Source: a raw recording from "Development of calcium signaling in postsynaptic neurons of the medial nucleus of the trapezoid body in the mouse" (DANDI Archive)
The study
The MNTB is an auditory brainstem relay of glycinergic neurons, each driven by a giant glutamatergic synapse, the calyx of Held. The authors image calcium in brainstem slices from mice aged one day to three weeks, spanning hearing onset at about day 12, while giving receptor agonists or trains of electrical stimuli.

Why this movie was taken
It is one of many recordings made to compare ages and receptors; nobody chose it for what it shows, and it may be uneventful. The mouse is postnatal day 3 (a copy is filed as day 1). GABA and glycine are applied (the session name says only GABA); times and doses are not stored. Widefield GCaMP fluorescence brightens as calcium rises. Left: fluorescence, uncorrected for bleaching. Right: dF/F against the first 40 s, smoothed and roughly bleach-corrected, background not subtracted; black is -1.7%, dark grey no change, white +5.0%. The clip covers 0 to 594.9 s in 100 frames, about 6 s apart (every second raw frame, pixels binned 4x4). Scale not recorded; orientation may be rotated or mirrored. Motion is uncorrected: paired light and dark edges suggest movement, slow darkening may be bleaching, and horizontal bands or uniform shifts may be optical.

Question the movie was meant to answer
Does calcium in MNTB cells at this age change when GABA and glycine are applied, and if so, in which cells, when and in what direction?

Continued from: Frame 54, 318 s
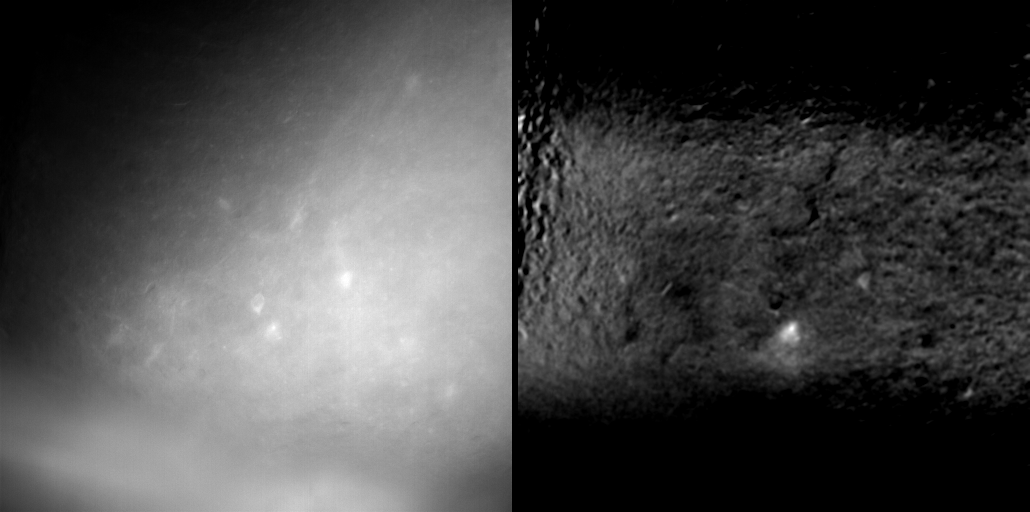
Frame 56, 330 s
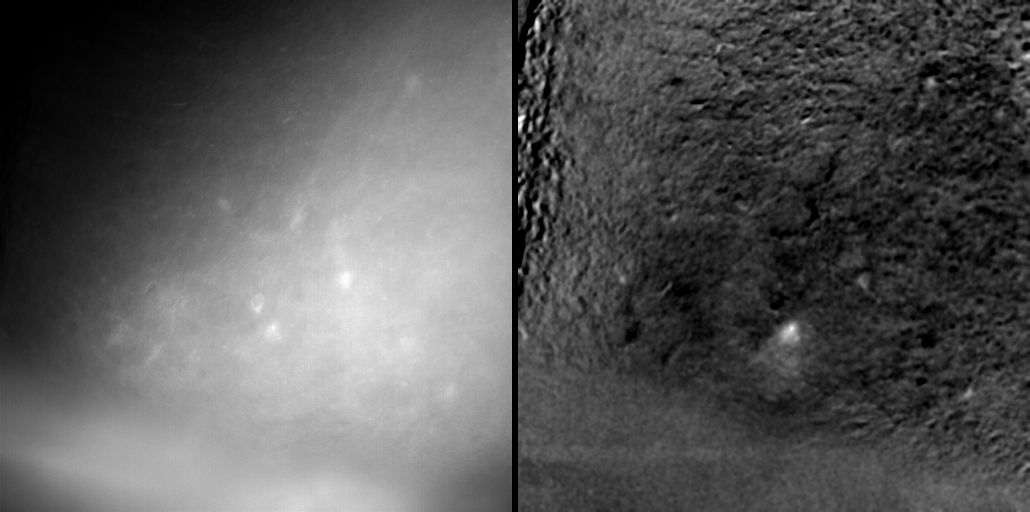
The active cell below the ring-shaped soma continues to hold its calcium high, with no new rise or clear decay over these 12 s. Its core stays the strongest signal, and with the band gone by 330 s the weaker fan below it is visible in full, so that spread has now lasted at least 30 s. Calcium entry or store release is probably still balancing the pumps in the soma and its processes, although a deeper active neighbour or a focus shift could supply part of the fan.

The low spots beside the thin process and at nearby labelled somata also persist. They look deeper at 324 s, but most of the tissue darkens with them and recovers by 330 s, so this is not a pulse of inhibition. A distant labelled soma toward the upper margin is slightly bright, much as it has been for several minutes; it has paired edges, so displacement could explain it. The nucleus still shows no shared response to GABA or glycine.

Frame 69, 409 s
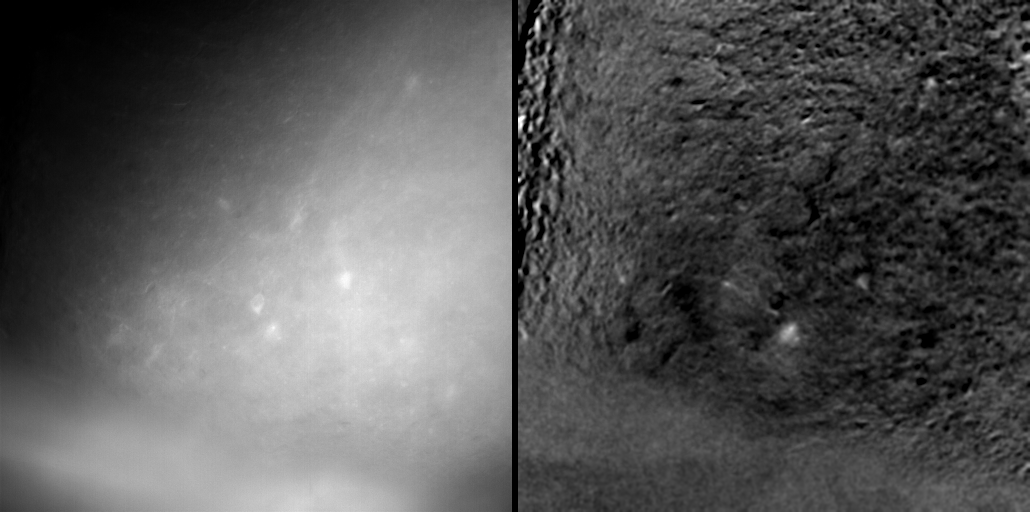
The cell below the ring-shaped soma loses most of its surrounding fan while its core declines slowly from 3.8% to about 3.1% above the tissue around it. The fan is still clear at 343 s, weaker by 355 s and back to a faint halo by 373 s. Calcium clearance in fine processes, whose high surface-to-volume ratio favours extrusion, could explain this, as could a deeper neighbour falling quiet. Because the core outlasts the fan, the two need not share one calcium source.

The low group beside the thin process deepens again by 373-385 s, but only by about 0.2-0.3%, and its core has not clearly recovered by 409 s. So small a change could be fluctuating calcium or focus.

Between that group and the ring-shaped soma, a faint, round radiating patch strengthens slightly, and one thin strand within it brightens from about 0.6% to 1.2% between 385 and 403 s. This may mark calcium rising in an astrocyte's process or a dendrite, though slight refocusing could look similar. These staggered, opposing changes still do not suggest a shared GABA or glycine response.

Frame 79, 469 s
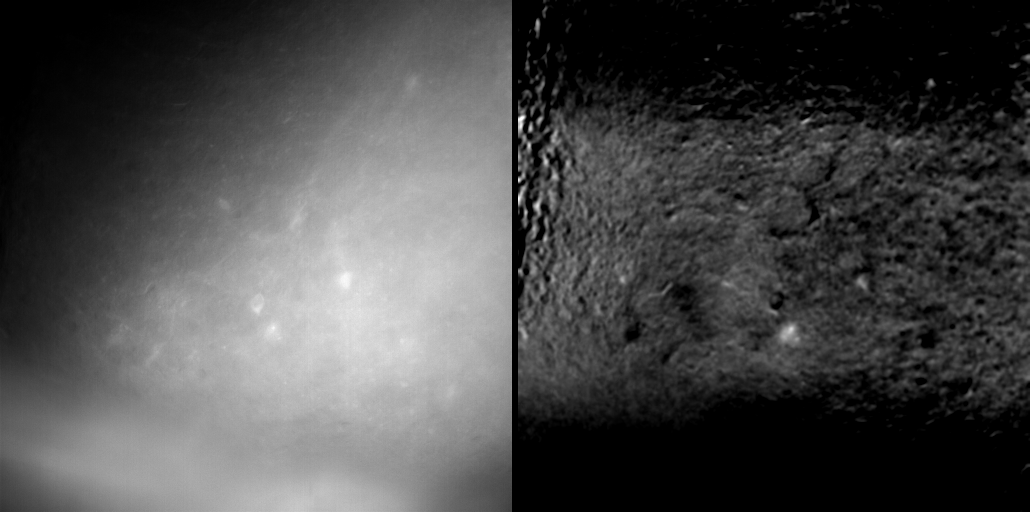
One brief calcium rise breaks an otherwise settled minute: at 463 s a patch at the far upper edge of the imaged tissue, beyond the process-bearing cell, brightens by about 1%. It was absent at 451 s and is gone by 475 s, with optical bands covering the area in between, and is cut off by the edge of the view. A burst in a neuron or a short glial transient would fit.

The cell below the ring-shaped soma keeps a compact raised core, but it is slowly losing signal, from about 3.1% to 2.8% above its surroundings, continuing the decline from its peak near 306 s. Entry or store release may be falling behind the pumps, although slow defocus or bleaching could also lower it. The fan does not return.

The radiating patch and its thin strand persist from 409 to 469 s with little change; so static a strand could equally be a refocused or displaced process. The low group beside the thin process looks deeper at 427 s, but much of the tissue dims with it, so this is not a pulse of inhibition. The dark spots at labelled somata hold or deepen slightly. Bands hide the upper and lower nucleus at 445, 457 and 469 s, and no shared GABA or glycine response is visible.

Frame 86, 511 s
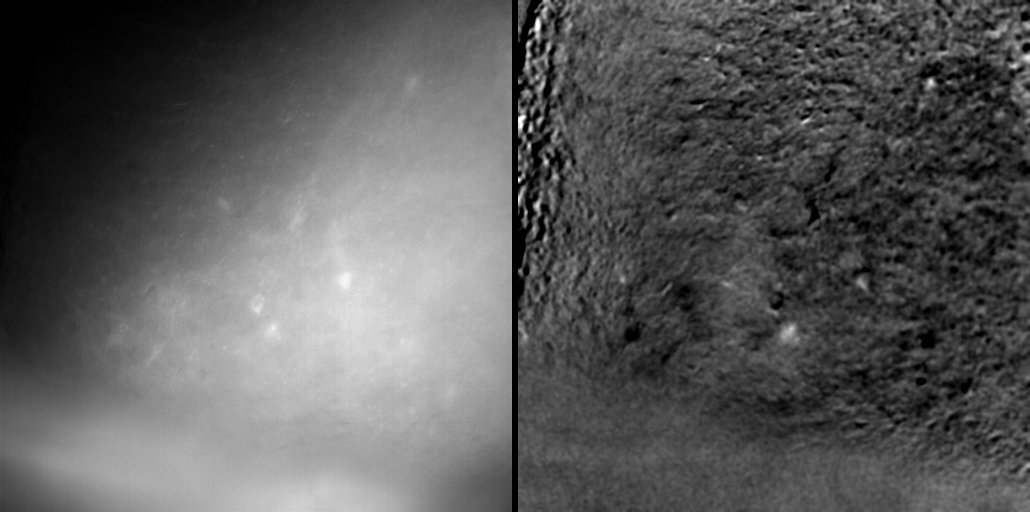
The MNTB stays near its settled state, with at most a very small local change. The low group beside the thin process looks slightly shallower from 493 to 511 s than at 481 s, by only 0.1-0.2%, while the compact dark soma nearby stays equally dark. A local rebound of calcium, perhaps as inhibition eases, could do this, but so small a change is within what focus or the shifting bands could produce. The adjoining radiating patch looks slightly more diffuse from 493 s, but its strand keeps its brightness, so it gives no evidence for an astrocyte event.

The cell below the ring-shaped soma keeps its raised core without a fan, now about 2.6% above the tissue around it, so its slow decline continues. With the bands gone, the distant upper soma is still slightly bright, and no hidden nucleus-wide GABA or glycine response emerges.

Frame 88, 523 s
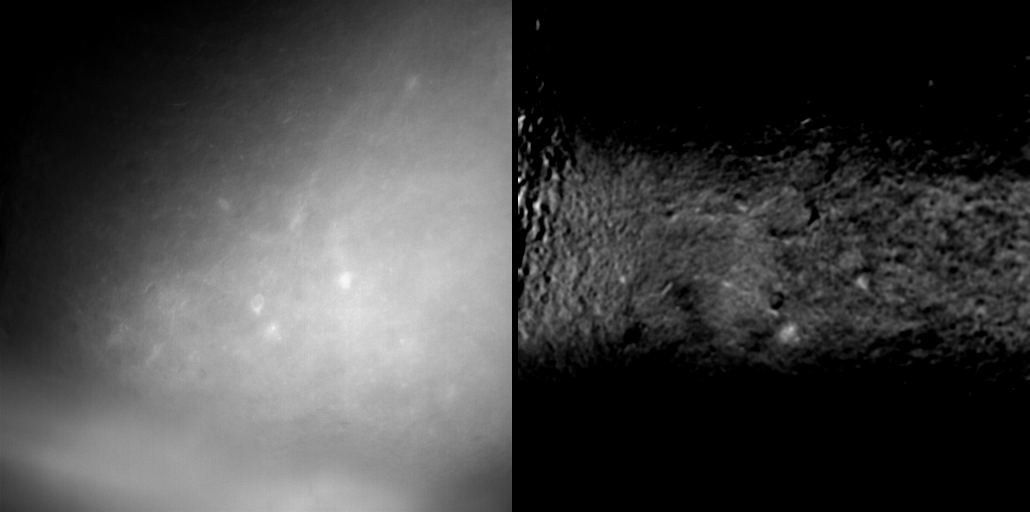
The MNTB cells show no clear new calcium change over these 12 s. The cell below the ring-shaped soma keeps its compact raised core, still without a fan. The brightest soma holds its slight elevation. Any true calcium load in these cells is therefore still matched by pumping, although a lasting focus change would look just as steady.

The low group beside the thin process darkens a little at 517 s, but the surrounding tissue dims with it, so the partial rebound noted at 511 s has neither clearly continued nor reversed. The adjoining diffuse radiating patch and its thin strand persist, standing out slightly more at 523 s only because the whole visible strip is brighter.

The abrupt loss above and below at 523 s is the optical band returning, since the same cells remain visible in the fluorescence. It hides the distant upper soma and lower margin, and says nothing about inhibition. The visible strip still shows no shared GABA or glycine response.

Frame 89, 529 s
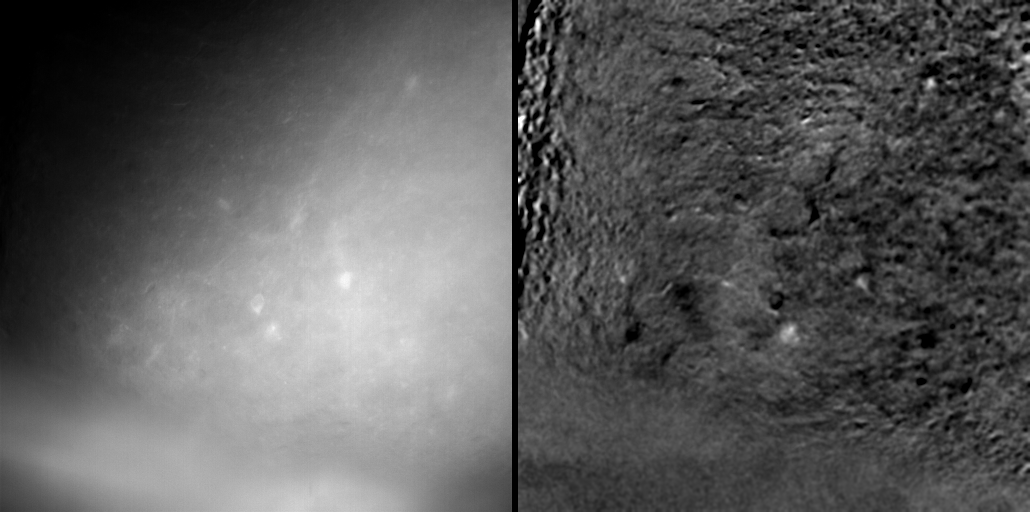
One weak, local change shows once the optical band lifts: tissue just above the process-bearing cell is brighter at 529 s than at 511 s, by about 0.2-0.3%. Its onset was hidden at 523 s. It may be a faint calcium rise in a deep cell or neuropil, but it is near the limit of what can be told from residual banding. A similarly faint rise lies near the lower margin. Otherwise the uncovered tissue is near baseline, so no widespread rise or fall was developing beneath the band.

The cell below the ring-shaped soma keeps its compact raised core without a fan, and the distant upper soma is again slightly bright. The low group beside the thin process and the compact dark soma nearby remain dark, and a small, elongated low spot below them looks the same as before the band. Lower resting calcium under GABA or glycine remains possible in these few places. However, the dark ring-shaped soma still has its light lower rim, so displacement or refocusing probably accounts for part of the pattern. The nucleus still shows no shared response.

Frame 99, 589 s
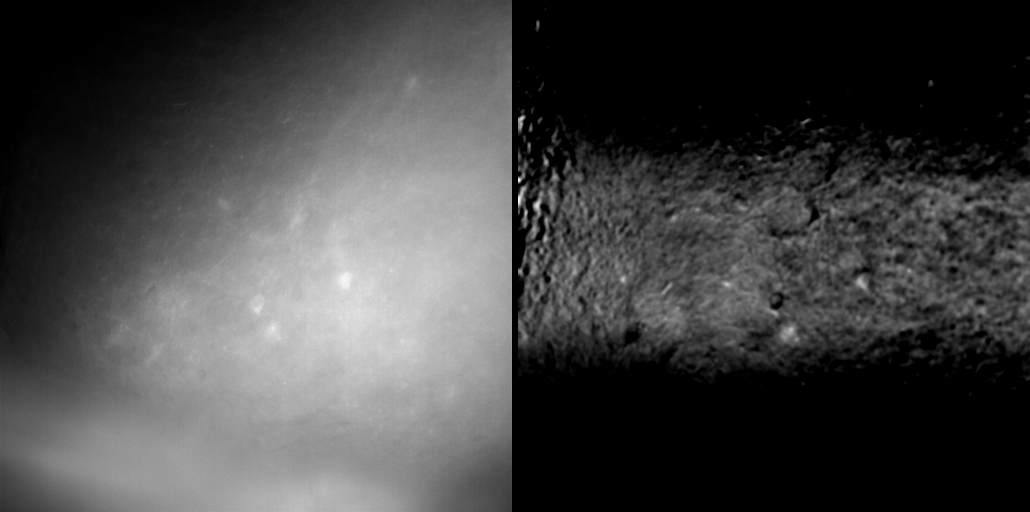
Two small groups of cells raise their calcium at different moments. At 541 s a soft patch just below the compact dark soma brightens by about 1.3% and the soma itself lightens partly; both are back at their earlier level by 547 s. So brief an event fits a burst in a neuron or a short glial transient. The soma's lightening may be its own activity or light scattered from the patch.

Between 583 and 589 s the low group beside the thin process reverses: a diffuse patch, brighter than the neighbouring tissue by about 1%, spreads over the dark core. It overlaps the sites that flared at 48-72 s, so the same cells may be active again. The process and ring-shaped soma keep the same edges, so a real local calcium rise is likelier than movement or bleaching, though scatter hides the cell type. It also shows that the long low period was not a lasting loss of these cells' ability to raise calcium.

The cell below the ring-shaped soma stays raised, though declining. Returning optical bands hide the rest; no shared response appears.

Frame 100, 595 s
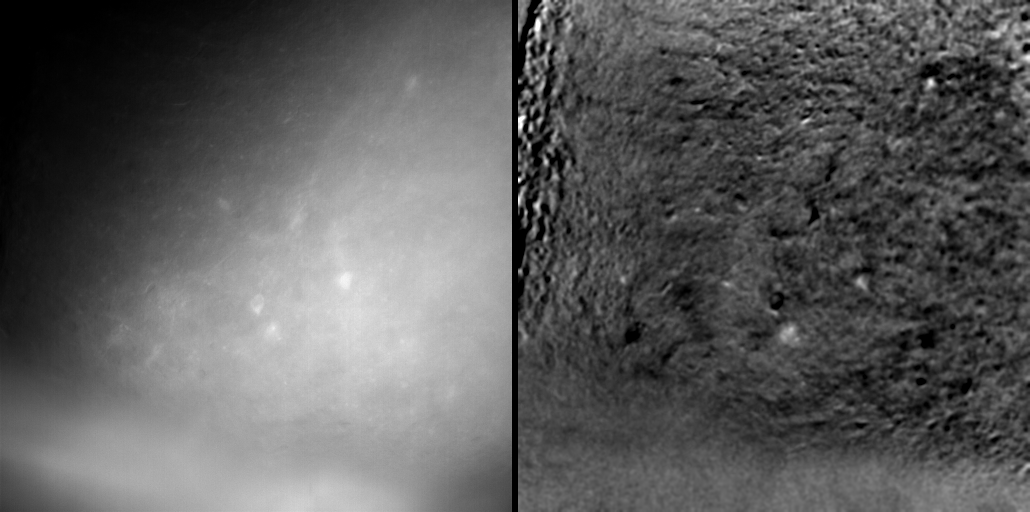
The low group beside the thin process loses its brief calcium rise: the diffuse patch seen at 589 s is gone within 6 s and the dark core is back. The whole strip dims as the optical band lifts, but a slice-wide band would not refill and then re-expose one local core, and the process keeps its edges. A short transient, cleared quickly by pumps and stores, is therefore likely, though a single frame cannot exclude a flicker in focus. The return to the previous low level shows that the event left no lasting change, but not why that level is low.

The cell below the ring-shaped soma ends with its core still raised, at about half its 306 s peak, and the compact dark soma stays dark. The uncovered upper and lower tissue shows no widespread rise. Over the whole movie, changes are local, staggered and of both signs, so without application times none can be assigned to GABA or glycine; a weak effect remains possible.

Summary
MNTB neurons relay timing signals to auditory brainstem circuits. At postnatal day 3, other work suggests, high internal chloride can make GABA and glycine depolarizing, perhaps enough to admit calcium. Here GCaMP showed only local, staggered changes. One cell or small group beside the thin process rose by about 2%, mostly between 42 and 48 s, held a plateau to about 60 s and cleared by about 90 s; an adjacent group flared at 72 s and was nearly gone by 78 s. The first site then dropped abruptly below baseline at 144-150 s, partly recovered by 300 s, and briefly rose again at 589 s. From about 150 s the labelled cell below the ring-shaped soma brightened slowly, peaking near 306 s at about 4% above its surroundings and declining to about half that by 595 s. A fan joined it at 288-300 s and was largely gone by 373 s. Brief events appeared elsewhere at 264, 463 and 541 s. Several labelled somata darkened gradually, which bleaching, slice movement and focus drift could explain. Most visible tissue showed no distinct response.

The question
The movie answers this only partly. Calcium probably changed in a few cells, in both directions. The clearest rises are the transients at 48-66 s and 72 s and the cell below the ring-shaped soma (306, 469 and 595 s). The abrupt drop at 144-150 s is the best candidate for a fall; the gradually darkening somata are weaker evidence. No synchronous, nucleus-wide rise or fall is visible in the unbanded frames, which argues against a strong shared response but not a weak, brief or masked one. In another recording from the same mouse, listed with the same agonists, much of the tissue brightened progressively, by about 15% at the median, so a broad rise could have been seen. Application times are missing, there is no drug-free recording to compare, the first transient begins around the end of the baseline period, and cell types are unidentified. Nothing can therefore be assigned to GABA or glycine, nor can the movie establish whether they depolarize these cells.

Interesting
1. The cell below the ring-shaped soma stays raised for minutes, slowly declining, while its fan comes and goes. Soma and processes may handle calcium separately, or a deeper neighbour may supply the fan. A real change is likely; calcium as its cause is moderately likely. Confocal z-stacks with a calcium-insensitive red marker would exclude refocusing, and calcium-channel blockers or store depletion would find the source.

2. The 48-66 s transient is slow, broad and faintly radiating, and a neighbouring flare follows it at 72 s, which may mean astrocyte activity or signalling between coupled cells. I am confident of both events, less of the cell type. Astrocyte-restricted GCaMP, faster imaging, and tetrodotoxin or gap-junction block would test this.

3. The site of the first transient falls in one step at 144-150 s, just as the slice's creep halts and reverses, and as the cell below the ring-shaped soma begins its climb. This could mark the agonists' arrival or merely a focus or perfusion change; the link is tentative. Timed agonists, receptor antagonists, a drug-free control and focus tracking would separate these.

